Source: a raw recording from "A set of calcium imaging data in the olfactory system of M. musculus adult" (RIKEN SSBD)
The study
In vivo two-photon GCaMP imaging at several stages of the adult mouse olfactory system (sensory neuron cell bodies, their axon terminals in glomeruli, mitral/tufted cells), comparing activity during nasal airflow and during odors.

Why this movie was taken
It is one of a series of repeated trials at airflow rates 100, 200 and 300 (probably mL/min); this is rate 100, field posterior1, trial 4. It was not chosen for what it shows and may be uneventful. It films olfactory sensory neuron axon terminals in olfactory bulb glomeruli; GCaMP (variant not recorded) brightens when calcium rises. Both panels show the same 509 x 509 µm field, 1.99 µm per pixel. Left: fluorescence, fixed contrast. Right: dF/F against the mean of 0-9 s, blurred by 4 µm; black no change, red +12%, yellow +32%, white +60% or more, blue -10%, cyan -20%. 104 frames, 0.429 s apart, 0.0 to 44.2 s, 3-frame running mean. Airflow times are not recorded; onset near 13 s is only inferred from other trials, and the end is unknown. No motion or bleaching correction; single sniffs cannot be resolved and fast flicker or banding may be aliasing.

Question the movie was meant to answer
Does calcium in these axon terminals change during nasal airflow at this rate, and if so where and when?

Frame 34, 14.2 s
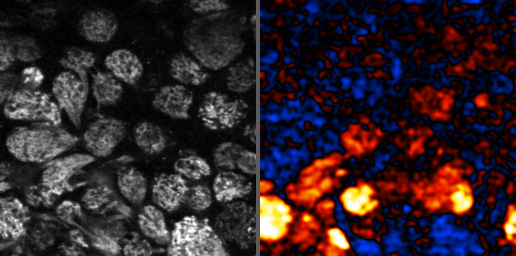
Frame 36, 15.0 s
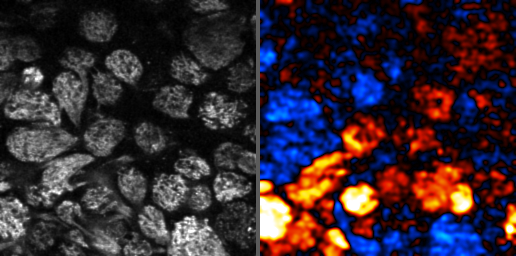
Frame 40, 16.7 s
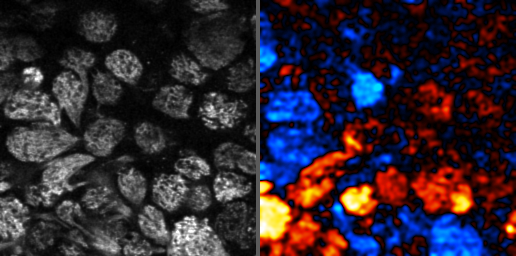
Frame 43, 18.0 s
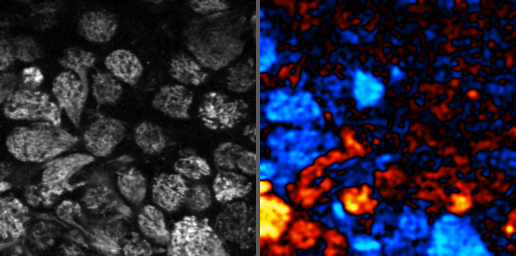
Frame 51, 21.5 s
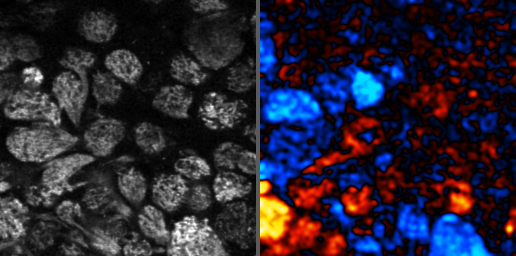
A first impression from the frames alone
Selected glomeruli drop below baseline during the inferred airflow, filling their outlines. Seen: GCaMP falls by about 10-18% in whole glomeruli while neighbours rise. The falls begin about a second after the rises and deepen to about 18-21 s. The deepest fall is in a glomerulus of only middling resting brightness, so brightness alone does not predict it. Known: dF/F can fall below baseline only if terminals had resting calcium to lose or the optics changed; GABA-B and D2 presynaptic inhibition act on these terminals. Inference: airflow may lower spontaneous or breathing-driven input for some receptors, or active glomeruli may suppress others through interneurons. A repeatable depth shift or blood-volume change remains possible. The notes report recurrence in other trials, which makes a single movement unlikely but does not exclude a stimulus-locked one.

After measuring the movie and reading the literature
Airflow dims some smell-input glomeruli below baseline
While air flows through a mouse's nose, many clusters of smell-nerve endings brighten, but four of the 41 outlined regions dim below their resting level in all six recordings examined and two more do so in five, for a reason that these films cannot settle.

Axons of olfactory sensory neurons that share a receptor gather in one glomerulus, so a change filling a glomerulus reports that receptor type. In this field airflow makes many glomeruli brighten and makes a repeatable few dimmer than at rest.

What is untested comes first. There is no reference dye, z-stack, drug, epithelial recording or airflow-free control, and all movies show one field. The cause is therefore inferred.

What is seen: 4 of 41 segmented regions fall more than 8% in all six trials, and 6 of 41 in at least five. For five fallers chosen in the main movie, 24 of 25 glomerulus-trials in the other movies fall clearly more than controls. The exception is the teardrop in 100_1. At rate 100 the late responses split almost evenly, 6-11 regions up and 6-8 down.

Optics explain it poorly but are not excluded. The tissue shifts by up to 0.22 pixel, in controls too; simulating 0.3 pixel changes means by less than 1%. Between-session changes cost more texture for less dimming in 133 of 141 comparisons. Against this, dim tissue around the round glomerulus, the teardrop and one control also falls in all six trials. The fall is deeper inside than around it in 25 of 30 cases, but for the teardrop only in 2 of 6, so I do not count the teardrop as a secure glomerular fall. Averaging and display cannot create a ten-second fall visible in the grey panel, though clipping inflates percentages.

Mechanism is open. The round glomerulus falls by about 28-29% in five trials at every rate, as if at a floor, which suits loss of tonic sensory input. But the other four deepen with riser activity across trials (r -0.88 to -0.93), and onset lags the rises in 29 of 30 cases, median 0.71 s. Both suit inhibition by active glomeruli. Rate changes both, so correlation cannot decide, and slow indicator decay may make part of the lag. Two regions fall at rate 100 and are net positive at 300, so opposing influences may meet.

The likely source, Iwata et al. 2017, could not be read; a file named Fig1D suggests the data are plotted there. The nearest opened paper, Zak 2020, notes inhibitory odour responses in OSN glomeruli; Homma 2013 had said none were seen in receptor axons. What remains as new is a fall evoked by airflow itself, in identified glomeruli, not found in the text that could be read.

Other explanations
1. Presynaptic inhibition (GABA-B/D2) driven by active glomeruli, about 0.35. For: 29/30 delayed onsets; four of five fallers scale with risers. Against: the round one does not (r -0.22); 100_1 has similar late risers (25% against 21-23%) but a mean fall of only 8% (0-9 s baseline); falls persist while risers decay from about 61% to 21%, though slow kinetics could do that. PMC7335155 says GABA-B reduction of OSN responses is largely intraglomerular.
2. Undershoot or adaptation within a glomerulus after excitation, about 0.1. Two regions, (152,223) and (69,212), fall in all four rate-100 trials and are net positive at 300; (152,223) first rises at 100 in three of four clear traces. Not seen as an initial rise in the five main fallers.
3. Focus or lateral movement, about 0.06. A real airflow-time shift of 0.02-0.22 px is present in controls too and still largely present at 30-38 s; a simulated 0.3 px shift changes means by less than 1%. Depth was never measured. The texture test fails 8 of 141 times. A control (124,65) loses high-pass contrast (slope 0.88) with its mean down 5%, so a small optical component is possible.
4. Diffuse dimming (blood volume, scattered light), about 0.06 as main cause. Against me: dim surrounds also fall, 6.5-11.7% around the round glomerulus, 11-17% around the teardrop, and 4-10% around control (124,65) in all six trials. Surrounds are 12-19% as bright, so out-of-focus light and black clipping inflate this. Inside is deeper than surround in 25 of 30: round, upper-left, bottom 6/6 each, left-edge 5/6, teardrop 2/6. The bottom's surround contains risers.
5. Display or dF/F artefact, below 0.02: visible in the grey panel.

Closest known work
Nearest opened: PMC7335155 (Zak 2020; passages). Same: GCaMP imaging of OSN terminals in vivo; says inhibitory responses were more easily detected in glomeruli than in OSN somata. Different: odours, with airflow held constant at 100 mL/min. Left as new: a fall evoked by airflow itself, repeated in named glomeruli.
PMC3578271 (Homma 2013; passages). Same: whole glomeruli fall below baseline. Different: odours, mixed pre/postsynaptic signal; states such responses "have never been observed" in receptor-axon terminals. The present films, described as OSN axons in the record, do show them.
PMC13116878 (2026; passages). Same: tonic glomerular activity partly sustained by endogenous and airflow-evoked OSN firing, leaving room for decreases. Different: awake mice, mixed indicator; no glomerulus-specific fall during added airflow in the passages read.
PMC8369031 (review; passages) cites Inagaki 2020 for receptor mixture interactions. Inagaki 2020 (its title reports widespread inhibition in OSNs) was not read; Xu 2020 was not available.
PMC9352350, PMC7073388 (passages): no OSN terminal decreases in the passages read; the second sets negative image values to zero.

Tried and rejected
My earlier claim that falls do not track riser activity across trials is withdrawn: it holds for the round glomerulus only. My earlier claim of sharp borders rested on one glomerulus; it now stands for four, and fails for the teardrop in 4 of 6 trials. My earlier three switching regions are two under a strict rule. Rate dependence weakens with the 0-9 s baseline: upper-left and bottom are no deeper at 200 than at 100.
Lateral shift: real, too small. Between-session depth templates: poor match, |r| at most 0.32.
Processing: the 3-frame mean and blur cannot make a 10 s fall, but they blur the delay. Fixed contrast clips: 4% of bottom-glomerulus pixels saturate, no zeros in any faller. The raw detector file, the offset and the last 0.8 s were not available. Fallers were chosen in the main movie, so the other five movies are the independent test. One segment (104,240) fell in five trials but not 100_1 (-0.7%). A glomerulus at (25,50) rises late in five trials and drifts in 100_1. Scripts failed partly in checks and were rerun in 26 and 39; two searches were refused.

